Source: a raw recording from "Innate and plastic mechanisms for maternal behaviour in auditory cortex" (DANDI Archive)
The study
The authors image calcium in excitatory or inhibitory neurons of the auditory cortex of female mice while playing pure tones, pup distress calls, or calls made faster or slower. They ask how much of the cortex's sensitivity to pup calls is innate and how experience with pups and oxytocin affect it.

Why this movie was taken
It is one of many recordings collected to compare the same kinds of cells before and after virgins live with a mother and litter. This one is the baseline: a pup-naive virgin C57BL/6 female, before co-housing. Single grey panel, in vivo two-photon imaging of a calcium indicator (type not recorded) in inhibitory neurons; a cell brightens as calcium rises with firing. Tempo-morphed pup calls (changed interval between syllables) were played; the session name includes 71b, listed as a prototypical call, but sound times are not stored, so changes cannot be matched to sounds. The clip is a 58.11 s excerpt (228 frames, about 3.9 per second) late in a 2020-frame recording. Each frame is a running mean of 7 frames (1.8 s), lightly smoothed, so brief events are blurred. Fine flickering grain is photon noise. Motion and bleaching are not corrected. Contrast is fixed; scale not recorded. The excerpt was not chosen for its content and may be uneventful.

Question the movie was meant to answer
How does the activity of auditory cortical inhibitory neurons in a pup-naive female vary while pup calls of different tempo are played?

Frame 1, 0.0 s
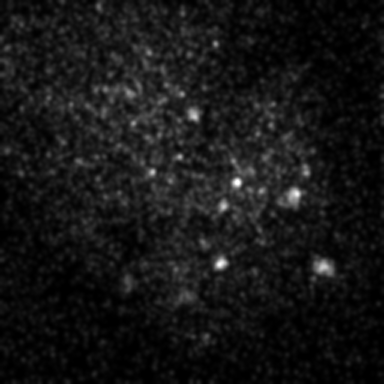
The inhibitory neurons of the auditory cortex are the cells on view here, a minority population (in mouse cortex generally about 10–20% of neurons) that releases GABA onto pyramidal cells and onto one another. Spikes open voltage-gated calcium channels, calcium binds the indicator, and the soma brightens, then fades over roughly a second as calcium is pumped out. From other work, sound drives these cells through thalamic and local excitatory input, and their inhibition shapes how precisely pyramidal cells follow a call's syllables. The experiment asks how this inhibition responds to calls of altered tempo before the female has lived with pups.

At this moment, about half a dozen somata or compact bright profiles stand out, sparsely scattered as expected for interneurons. The larger ones are probably cell bodies in the focal plane; the smallest, roundest spot could be a small soma, a dendrite cut across or an indicator-filled cell. A dimmer profile abuts one bright soma, and a short thin process near the round spot is probably a dendrite. The diffuse grainy haze probably mixes fine neurites with photon noise. One frame cannot separate firing from high resting calcium or strong indicator expression, so these cells are only candidates for activity until their brightness changes.

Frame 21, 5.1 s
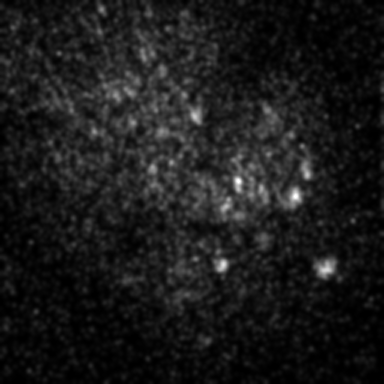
The interneurons show a shared dip and partial recovery, which may combine a calcium change with tissue movement. The small round profile, its neighbour just below and the isolated soma farther down dim over about 3 s; the neighbour almost disappears. By 4.4–5.1 s they partly recover, while the surrounding neuropil and an elongated profile above the paired bright soma become brighter than at the start. The brighter soma of that pair stays bright throughout, so the whole field did not simply gain or lose signal.

A common drive, such as sound or arousal, could raise calcium in several interneurons and their dendrites together. However, the returning profiles are stretched or broken up, the thin process has gone, and faint new profiles appear. That favours a small movement of the brain, changing which cells lie in focus, as at least part of the cause. The elongated profile is a candidate for real activation, but this interval does not establish a call response.

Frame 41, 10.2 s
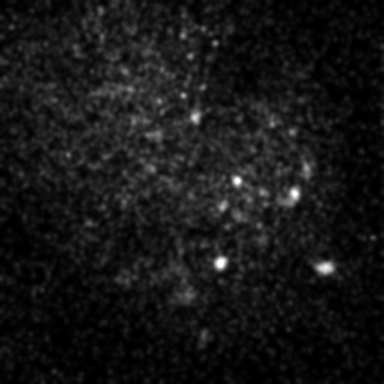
The interneurons and their neurites complete a shared signal rise, which peaks near 6 s and then clears. The neuropil around the central cells climbs roughly 50% above its level at 2–3 s, is halfway up by about 4.3 s, and is halfway back down by about 8.3 s. The round profile, the upper neuropil profile, the right-edge soma and the elongated profile above the pair all gain signal by about 6–7 s. A common drive to many cells and fine processes, from sound or arousal, could raise calcium together in this way.

The isolated lower soma follows a different course. It joins the rise near 5.5 s, dims around 6.9 s, then brightens by 8.4 s and stays bright through 10.2 s as the haze falls. Separate firing could keep its calcium high, though its compact shape also fits refocusing.

Small movements remain an alternative for single cells. The round profile's thin process comes and goes, the paired soma changes shape, and small puncta emerge near the top, possibly varicosities of neurites entering focus. The elongated profile fades after 6 s in step with the neuropil, so its brief brightening is better explained by the shared rise than I first allowed.

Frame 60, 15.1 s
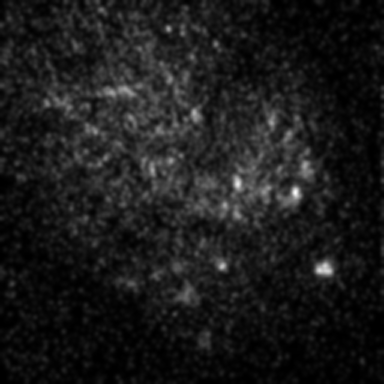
The lower isolated interneuron loses most of its signal between 10.2 and 11.8 s and stays dim through 15.1 s. It remains round and in place as it first fades, as expected if firing ended and calcium was cleared. However, the 1.8 s averaging would turn even an abrupt loss of focus into a similar decline, so the decay rate cannot be used to identify the cause.

The small round profile weakens more slowly, until about 13.6 s, then partly recovers as an elongated shape. Meanwhile the dim partner of the paired soma fades around 12.8 s and is visible again by 15.1 s, while the brighter cell persists. Neuropil signal rises from about 14 s, and a thin, probably dendritic or axonal process becomes clear in the upper left from 12.8 s. A shared input could raise calcium in these neurites while the lower soma stays quiet, but stretched profiles and newly resolved processes point to tissue movement contributing again.

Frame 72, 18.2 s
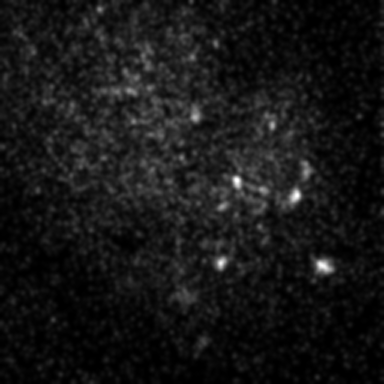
The interneurons and neuropil rise together again, about ten seconds after the previous shared rise. The haze of fine neurites peaks near 15.9 s, roughly 40% up, and is halfway back down by about 17.3 s. The right-edge soma and the brighter paired soma gain signal by 15.5–16.5 s, and the round profile by about 16.5 s. A returning common input could raise calcium in all of them, and the similar spacing hints that it repeats regularly.

The isolated lower soma joins more slowly: it starts to gain near 15 s, peaks around 17.7 s while the haze falls, and is compact by 18.2 s. Firing that outlasts the shared input could produce this lag. The round profile's thin process is visible again at 17.7–18.2 s, running toward the paired soma, so a small change of depth may also contribute.

A small profile in the upper neuropil brightens to about 16.6–17.2 s, then dims by 18.2 s, as a brief calcium rise would. It also changes from irregular to oval, so refocusing could explain it too.

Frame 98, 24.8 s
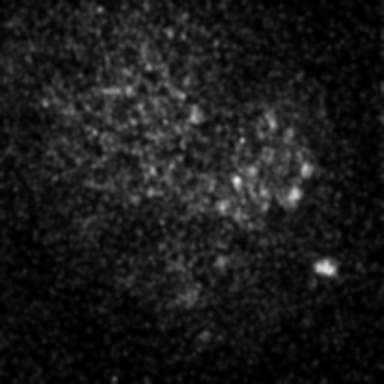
The interneuron neurites appear to undergo a rapid, shared calcium rise at the end of this interval. Between 23.8 and 24.8 s the neuropil brightens both around the round profile and paired soma and across the upper left. The elongated profile above the pair becomes bright and compact too. Several landmarks, including the upper-left process, keep their places as they brighten, which makes a real calcium rise more plausible. It follows the rises that began near 4 and 14 s at almost the same spacing, about ten seconds. A repeated sound, or a movement or arousal response to it, could drive such a series, but no particular call can be assigned.

The lower isolated soma does not join in: it fades by 20.5 s and stays dim. It did brighten during the first rise and gained more slowly during the second, so it is not consistently opposed to the neuropil. The large soma near the right edge dims at about 20.0–21.5 s, then recovers with the neuropil by 24.8 s, as a pause in firing followed by shared drive might produce. Yet the thin process is lost and the paired soma's dim partner becomes clearer from 22.5 s, so a focal shift probably contributes.

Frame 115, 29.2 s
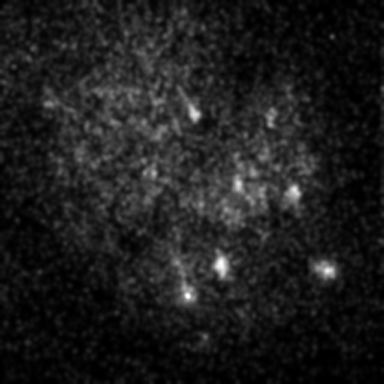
The shared neuropil rise peaks near 25.8 s and then clears, and the lower isolated interneuron brightens as it does so. The upper neuropil profile, the right-edge soma and the brighter paired soma all gain signal by about 26 s, while most landmarks keep their arrangement. That strengthens the case for a common calcium rise. The isolated soma stays dim until about 25.5 s, then becomes a small bright spot by 26.4 s; delayed firing could do this, or its return to focus.

From about 27.6 s the tissue moves. The paired soma is displaced and stretched by 28.4 s, the elongated profile above it is lost, and the upper profile gains a thin, probably dendritic process. The isolated soma widens and lengthens by 29.2 s, which firing cannot do. Its neighbour below, only a diffuse patch until then, shows a faint process at 28.4 s and a bright core joined to it by 29.2 s. A burst could fill soma and dendrite with calcium this quickly, but a new focal depth probably contributes. The haze also climbs again after 28 s, too soon for the ten-second spacing and together with the movement, so this rise may have a different cause.

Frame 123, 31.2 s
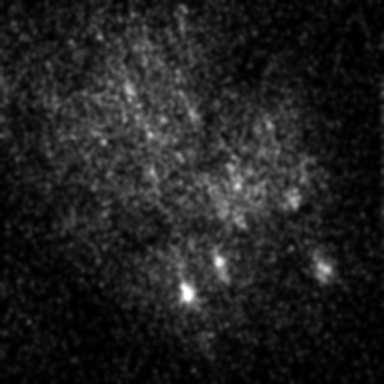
The interneuron below the isolated soma shows the strongest brightening of this interval, while the neuropil climbs past its earlier peaks. The cell's small core at 29.2 s becomes a compact, bright soma by 30.0 s and is still very bright at 31.2 s, as sustained firing and calcium entry would produce. Yet its dendrite-like process fades between 29.4 and 30.5 s, whereas a burst filling the cell would more likely brighten both. The focal plane may instead have moved off the dendrite and into the soma.

The haze keeps rising instead of clearing after a second or two as in the earlier shared rises. It does so while the brain moves, so body movement or arousal may be driving the neurites, although a new focal depth could also add signal.

The isolated soma rounds up by 30.0 s, then weakens and grows a tail by 31.2 s. By then several cells are stretched in the same direction, which suggests sideways brain movement smeared by the averaging. That could dilute the isolated soma's signal, but not by itself explain the lower cell's gain, so firing or refocusing remains necessary there.

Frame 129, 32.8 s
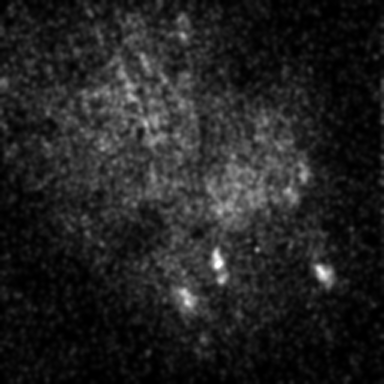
The interneuron below the isolated soma loses much of its signal, while the isolated soma and the large soma near the right edge become brighter. The lower cell dims steadily and is broad and patchy by 32.8 s. If its firing has waned, calcium pumps and buffers would clear the signal about this fast, but smearing or a focal shift would also lower its peak.

The isolated soma separates into two spots by 31.7 s, and their relative brightness changes until the upper dominates at 32.8 s. A soma cannot divide this way. The averaging has probably combined two positions of one moving cell, although a second structure entering focus is possible. The right-edge soma stretches along a similar direction by 32.3 s before becoming compact, which supports movement.

In the upper-left neuropil, thin parallel processes, probably dendrites or axons, sharpen from 32.3 s. The haze meanwhile reaches its highest level so far, well above the earlier shared rises, so the neurites may be strongly driven during this movement even as the lower soma fades.

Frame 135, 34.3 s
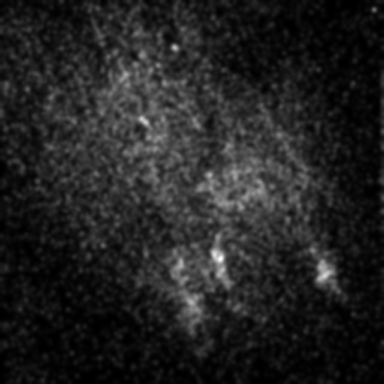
The interneuron somata lose peak signal together while fine processes become visible, a combination that fits tissue movement better than a shared drop in firing. The right-edge soma dims from about 33.5 s and becomes ragged, with extensions at both ends by 34.3 s. The lower cell breaks into a diffuse streak, and a faint patch appears above it by 34.0 s. Falling calcium could dim these cells, but it would not lengthen them along a similar axis.

The isolated soma's two spots join into one elongated body by 33.0 s, favouring one displaced cell over two, though overlapping structures remain possible. From 33.8 s a thin process, probably a dendrite, leaves its upper end. In the neuropil, two profiles along the right margin fade, and a long, thin neurite emerges there by 34.3 s, pointing toward the right-edge soma; a connection is not resolved. The upper-left parallel processes blur, leaving one short bright segment. No cell shows a convincing new activation.

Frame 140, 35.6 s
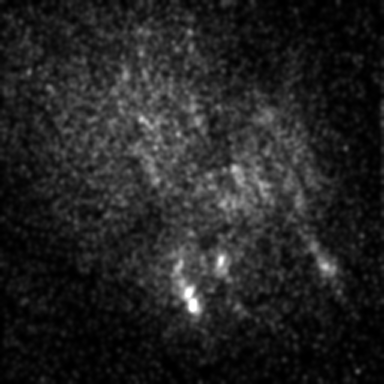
The interneuron below the isolated soma regains a strong signal within about half a second, as a burst of firing and calcium entry could produce. Its diffuse streak gives way to one bright core at 35.1 s, and a second appears just above it by 35.3 s. By 35.6 s both are intense, with a faint process, perhaps a dendrite, running up from them. As with the isolated soma earlier, the two spots are more likely one displaced cell averaged in two positions than two cells firing together, though touching neighbours cannot be excluded.

The other cells do not share this gain. The isolated soma shortens, loses its thin process and becomes compact, while the right-edge soma narrows into a streak by 34.8 s and then keeps a small core with an extension toward the upper neuropil. Several fine neurites and the bright punctum near the top also disappear. This favours continued movement through focus; the lower cell may also be firing, but a call response cannot be assigned.

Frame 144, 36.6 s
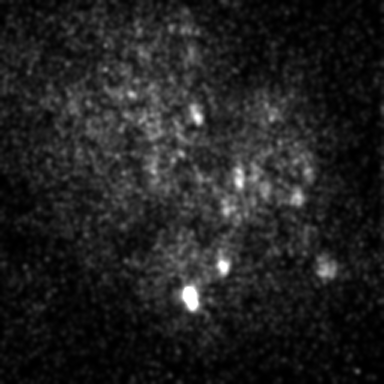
The interneurons settle into compact shapes as the tissue apparently steadies, and the cell below the isolated soma brightens more than its neighbours, making it the best current candidate for firing. Its two cores fuse by 35.8–36.1 s into one soma that is very bright by 36.6 s, which supports one displaced cell rather than two firing together. Sustained spiking could keep calcium this high, whereas steadier averaging should sharpen every cell. The isolated soma, however, mainly becomes more compact, and the right-edge soma becomes rounder without a clear gain. Since the lower cell's upward process is also lost, a focal shift into its soma remains possible.

The right-edge soma loses its extension by 36.4 s, so that streak was probably partly motion smear. Several profiles emerge together in the neuropil from 36.1 s, including an oval one in its upper part, while the haze thins slightly. That joint sharpening fits reduced motion or refocusing better than a shared call response.

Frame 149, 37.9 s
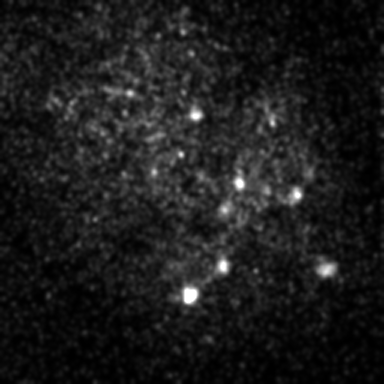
The cell below the isolated soma begins to lose signal while the other interneurons return to stable focus. The upper neuropil profile and the elongated profile nearer the field's centre shorten into compact spots from 37.1 s, and the right-edge soma tightens and brightens. The haze falls quickly as fine neurites sharpen in the upper left, so the strong drive to the neurites that accompanied the movement has probably ended. Calcium clearance would lower the haze, but it would not round up separate cells together.

The lower cell loses its extension by 37.4 s, yet its core stays the brightest in the field. Its elongated shape at 36.6 s therefore probably still included some motion smear. Its total signal falls by at least a fifth between 36.9 and 37.9 s; sharper focus alone should not do this, while waning firing would. Saturation hides part of the fall. A faint process now runs between it and the isolated soma, probably a dendrite or axon; no synapse is resolved.

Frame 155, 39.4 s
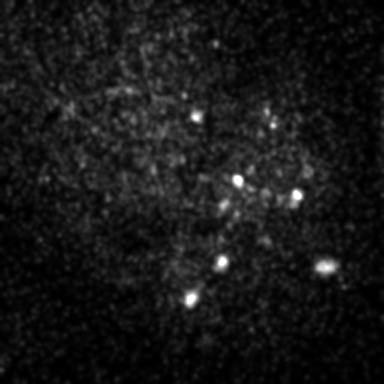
The cell below the isolated soma keeps losing its lead while other interneurons hold or gain signal, so a firing bout there is probably ending. Its signal falls by about a third between 37.9 and 39.4 s, continuing a decline already under way, but it is still bright at 39.4 s. Smooth calcium clearance over a few seconds could do this, without a complete stop in spiking. The compact central profile, the bright soma beside it and the right-edge soma brighten modestly as the haze thins, so the somata do not share a general fall even though the neurites lose signal.

Small movements continue. The lower cell shifts slightly away from the isolated soma, while the isolated soma and central profile shift the other way, and the process between the first two disappears after 38.4 s. Uneven displacement or a changing depth could cause this; sideways movement of the whole tissue could not. These shifts are small, however, and most landmarks are now sharp and close to their usual arrangement.

A row of faint beads, probably varicosities of a neurite, sharpens between the central cells and the isolated soma from 38.7 s, favouring refocusing over a shared call response.

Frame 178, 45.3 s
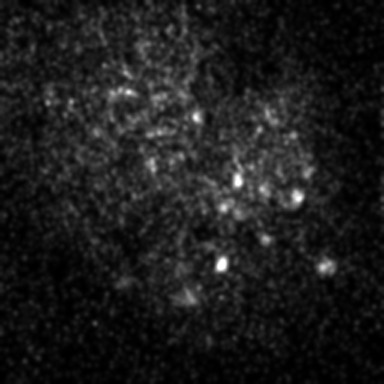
The cell below the isolated soma loses its calcium signal over about 3 s, while the isolated soma stays bright. The lower cell fades smoothly from 39.4 to 42.5 s, in place, losing the larger part of its remaining excess about every two seconds. The surrounding cells stay sharp through 42.5 s, so the end of a firing bout and slow clearance from the cell explain this better than drift out of focus. It returns to the broad, faint patch seen early in the movie, probably its resting appearance.

A brief focal shift follows. Between about 43.3 and 44.5 s the upper neuropil profile, the bright soma right of the central profile and the right-edge soma all lose signal, and the right-edge soma turns mottled. The central profile shifts and gains a process, probably a dendrite. Such joint changes in shape fit a different slice through the tissue.

Between 44.3 and 45.3 s the neuropil brightens quickly, especially in the upper left, where short curved neurites sharpen. This rise starts about twenty seconds after the one near 24 s, twice the earlier spacing, so it fits a repeated input if one repeat was masked by the large movement. The isolated soma stays bright throughout.

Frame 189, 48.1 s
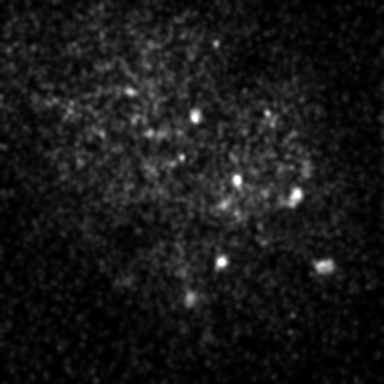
The neuropil signal completes another shared rise and subsides, with several interneurons recovering alongside it. The haze is strongest around 45.8–46.6 s, more than half above its level near 42.5 s, and is halfway back down by about 47.6 s, as it would be if a shared input to fine neurites ended and their calcium was cleared. The right-edge soma gains signal from 45 to about 47 s, as it did in the first three rises, so it may receive the same drive.

The upper neuropil profile also brightens to 47.1 s and stays bright as the haze falls. It is mainly regaining the level it had before its dip near 44 s, however, so recovery of focus explains it at least as well as new firing. The central profile loses its process and becomes compact by 47.1 s, and the curved neurite in the upper left shrinks to a short spot, which also suggests a returning focal plane. From 47.1 s small puncta appear, probably varicosities or dendrites cut across. The soma right of the central profile changes from a dim crescent at 46.3–46.6 s to a brighter oval, as a different optical slice could produce.

The cell below the isolated soma becomes more compact and gains only modestly, so no renewed large burst is evident.

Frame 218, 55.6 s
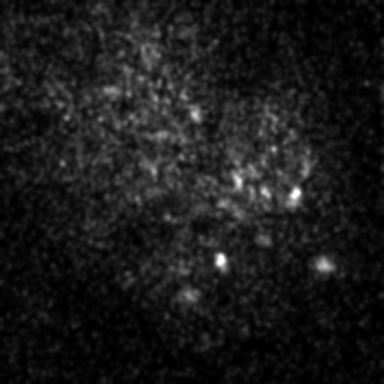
The two lower interneurons trade brightness, more likely because the focal plane drifts between them than because one inhibits the other. The isolated soma dims from about 49 s and is weak by 51.7–53.0 s, while the cell below it brightens to a peak around 50.7–51.7 s. The order then reverses: the isolated soma is compact and bright by 54.3 s as its neighbour becomes a broad patch. Alternating firing could do this, but a soma that spreads as it fades suggests loss of focus.

The upper neuropil profile fades over about 4 s, in place, and is mottled by 53.0 s before partly recovering. The right-edge soma fades over the same seconds and stays weak to 54.3 s, while the bright soma right of the central profile holds its signal. Three separate cells losing signal together, with no fall in the already low neuropil, fits a shared depth change better than one cell's calcium clearance.

Between 53.0 and 55.6 s the neuropil brightens, steeply from about 54.5 s, particularly around the central profile. That is again about ten seconds after the previous rise, so a regularly repeated input probably contributes. A straight neurite visible in the upper left at 54.3 s is gone by 55.6 s, so depth is still changing.

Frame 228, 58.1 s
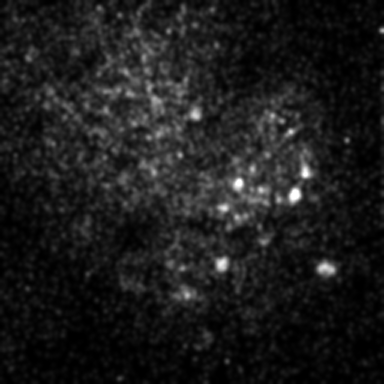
The shared neuropil rise peaks once more near 57 s, and the profile just above the bright soma to the right of the central profile becomes the best candidate for firing with it. That profile brightens from about 55.6 to 57.3 s and stays bright to the end. Calcium entry during spiking could fill it and the thin process, probably a dendrite, extending from its upper end. It also brightened with the rises near 6 and 26 s, though less, so a variable response to a repeated input is plausible. A faint strand appears toward the bright soma below, but no synapse is resolved.

The right-edge soma gains signal over the same seconds, as in several earlier rises. The haze around the central group begins to thin only after about 57.2 s, as clearance of calcium from neurites would allow. Refocusing still contributes: the central profile shortens into a compact spot by 57.3 s, and puncta and an oblique neurite sharpen nearby. The isolated soma instead dims and broadens by 56.8 s as it shifts slightly, so loss of focus is likelier there than a pause in firing.

Over the excerpt, the neuropil rises at regular intervals point to a repeated shared drive, but no particular call or tempo can be assigned.

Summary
Auditory cortical inhibitory neurons convert firing into calcium entry, and the indicator brightens until pumps and buffers clear the calcium. Through GABA release, such cells are known to shape how pyramidal neurons follow sounds. Here, about half a dozen sparse somata sat in a haze that probably includes their neurites. The neuropil rose and cleared five times, peaking near 6, 16, 26, 46 and 57 s, by roughly 40–85% around the central cells. The right-edge soma, the upper neuropil profile and the profile above the bright soma often gained signal with it; the isolated lower soma followed its own course. From about 28 to 37 s strong brain movement stretched, doubled or hid somata, and the neuropil rose to its highest level. The cell below the isolated soma, until then a dim patch, became intense by 30 s, wavered during the movement, and was brightest near 37 s. It then faded smoothly in place by about 43 s while its neighbours stayed sharp, which favours real calcium clearance. Later changes, such as the two lower cells trading brightness near 49–54 s, are better explained by changing focus.

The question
This movie does not answer the tempo question: without sound times, no change can be assigned to a call or compared across tempos. It does describe the variation. The main pattern is a shared rise about every ten seconds, probably tied to the presentation schedule, with a size that differs from one repeat to the next. Which tempo came with which rise is unknown. On top of this, individual cells differed: at 39.4 s the lower cell was still intense while most neighbours held an ordinary level, and at 58.1 s that cell was dim while the profile above the bright soma was strong. The smeared somata at 34.3 s show why brightness alone cannot be trusted. Nor does a steady soma prove a lack of response, since averaging blurs brief events and saturation can hide changes.

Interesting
1. The neuropil rises follow a clock of about 10.2 s (40 frames). Four other recordings, two from this mouse and two from other mice, show the same period, and their rises fall at nearly the same point in that cycle when counted from the start of each recording; one further mouse showed it only weakly. A free-running arousal rhythm should not keep phase with a recording's start, so a scheduled event, most simply the sound, is the likely trigger, with onsets here near 4, 14, 24, 35, 45 and 55 s (the one near 35 s is hidden by movement). One of those recordings used pitch-shifted calls, so the rhythm is not specific to tempo. High confidence in the timing, moderate that sound causes it. Sounds can also trigger brief whisker and body twitches (PMC13326863), so part of the rise could be movement-related. Test it with recovered sound times, silent trials, and video of face and body.

2. The lower cell was brightest during and just after the movement episode and then decayed over seconds, with the neuropil also at its highest. It could be an interneuron driven by arousal or locomotion; VIP cells in auditory cortex are reported to be activated during movement (PMC6751373). Low to moderate confidence, since its onset coincided with a change of focus and its subtype is unknown. Test it with running and pupil records, volumetric imaging, a calcium-independent second fluorophore and subtype labelling.

3. The profile above the bright soma brightened with its process at 56–58 s, and less strongly with the rises near 6 and 26 s, while the soma below changed little at the last one. This could be one neighbour responding to some presentations and not others. Low to moderate confidence. Test it with faster imaging and many repeats of each tempo.

